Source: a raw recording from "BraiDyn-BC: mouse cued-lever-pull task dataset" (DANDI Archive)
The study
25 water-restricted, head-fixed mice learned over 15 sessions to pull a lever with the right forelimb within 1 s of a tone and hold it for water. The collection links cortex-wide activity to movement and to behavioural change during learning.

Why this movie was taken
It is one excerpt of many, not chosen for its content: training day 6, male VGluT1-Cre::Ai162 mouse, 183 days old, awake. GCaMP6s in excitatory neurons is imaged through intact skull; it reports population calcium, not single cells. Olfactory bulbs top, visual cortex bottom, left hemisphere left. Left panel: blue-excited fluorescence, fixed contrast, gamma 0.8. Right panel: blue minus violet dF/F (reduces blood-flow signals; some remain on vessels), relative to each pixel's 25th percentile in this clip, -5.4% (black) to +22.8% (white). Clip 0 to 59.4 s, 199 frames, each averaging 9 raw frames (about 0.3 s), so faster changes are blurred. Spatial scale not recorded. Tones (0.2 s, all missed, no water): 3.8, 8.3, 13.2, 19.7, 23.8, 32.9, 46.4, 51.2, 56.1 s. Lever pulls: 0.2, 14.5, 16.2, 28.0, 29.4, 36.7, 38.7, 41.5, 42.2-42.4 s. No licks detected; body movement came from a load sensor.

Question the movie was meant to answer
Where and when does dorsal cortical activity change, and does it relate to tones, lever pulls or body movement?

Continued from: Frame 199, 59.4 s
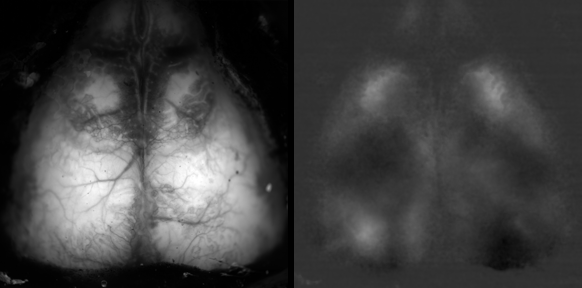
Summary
Excitatory neurons across the dorsal cortex form coupled frontal, somatosensory, retrosplenial and visual networks, probably coordinated by callosal, corticocortical, thalamic and arousal inputs. Here they never settle, but pass through mostly bilateral states lasting from about 0.3 s to a few seconds.

Anterolateral frontal and lateral somatosensory cortex are active together at 9.6-9.9, 19.8-24 and 50.7-51.3 s. Frontal activity is followed by central somatosensory activity at 38.4-39.0, 42.3-42.9 and 52.8-54.3 s. The olfactory bulbs come on with oblique lateral-posterior bands, although the rest of the cortical map varies. Visual cortex dominates at 8.4, 12.3, 24.9 and 47.7 s, and medial frontal and retrosplenial cortex at 3.0, 45.6 and 58.2 s. Broad surges at 3.9 and 55.2 s have nearly the same map and collapse within 0.3-0.6 s. The uncorrected fluorescence changes equally and the brain shifts by at most about 0.1 pixel, so these are mainly real, brief synchronous volleys. Slower blood-volume change probably deepens the troughs after some surges. The clip ends at 59.4 s with frontal cortex active and the two visual cortices diverging.

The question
Partly. The movie shows where and when activity changes, and links some of it to pulls and body movement, by correlation only.

Tones: no consistent response. Averaged over nine tones, no area changes more than at random times. Rises near tones often began beforehand (8.4, 32.7, 51.0 s), and a surge like the one at 3.9 s occurred without a tone at 55.2 s. Small or variable responses remain possible.

Pulls: central, probably hindlimb and trunk, cortex rises by about 3 percentage points on both sides around the eight pulls with a baseline, more than at random times. In the average it peaks 0.3-0.6 s after the pull, although single rises can begin earlier (29.1, 36.0 s) or occur without a pull (54.0 s). Frontal activity accompanies some pulls (28.2, 38.4, 42.3 s), but also occurs without them (9.6, 20.1, 57.3, 59.4 s) and shows no consistent change. No consistent left forelimb focus emerges, so posture or whole-body movement may contribute.

Body movement: in 2 s averages of the load sensor, the bulbs are higher when the mouse moves more (rank correlation 0.53; about +4% at load 0.8 or more, +1% at 0.3), and central and lateral somatosensory cortex rise more weakly (0.39 and 0.47). The bulb and central relations also hold on training day 1 of this mouse, and the central one on day 12. Frontal cortex does not follow load: it stays active through stillness at 18-26 s. Two-second averages cannot order cause and effect. All tones were missed, so no successful trial is available for comparison.

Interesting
1. The bulbs switch on during movement bouts, and the right oblique lateral-posterior band stands out from its surroundings when they are active (correlation 0.57). This could be sniffing coupled to whisking, as rodent brainstem circuits allow (PMC4887653). I am confident in the association, less in the cause. Nasal airflow and whisker video, with naris block, would test it.

2. A sustained frontal-sensorimotor state runs for about 4 s from 19.8 s with body load at 0.3, no pull and quiet bulbs. It could reflect facial movement, arousal or internal drive. Confidence is high that gross body movement is not its source. Face video and pupil size would separate the others.

3. The visual cortices can diverge: right-dominant at 9.0 s, but a left focus with a right trough at 59.4 s. Eye movement, lateralised input or local spontaneous activity could explain it. I am fairly sure of the asymmetry. Eye tracking and recording in darkness would test this.

4. The surges at 3.9 and 55.2 s could be arousal-linked volleys or, less likely, epileptiform flashes known from some GCaMP6 lines (PMC5604087). Faster frames and a field-potential electrode would decide.

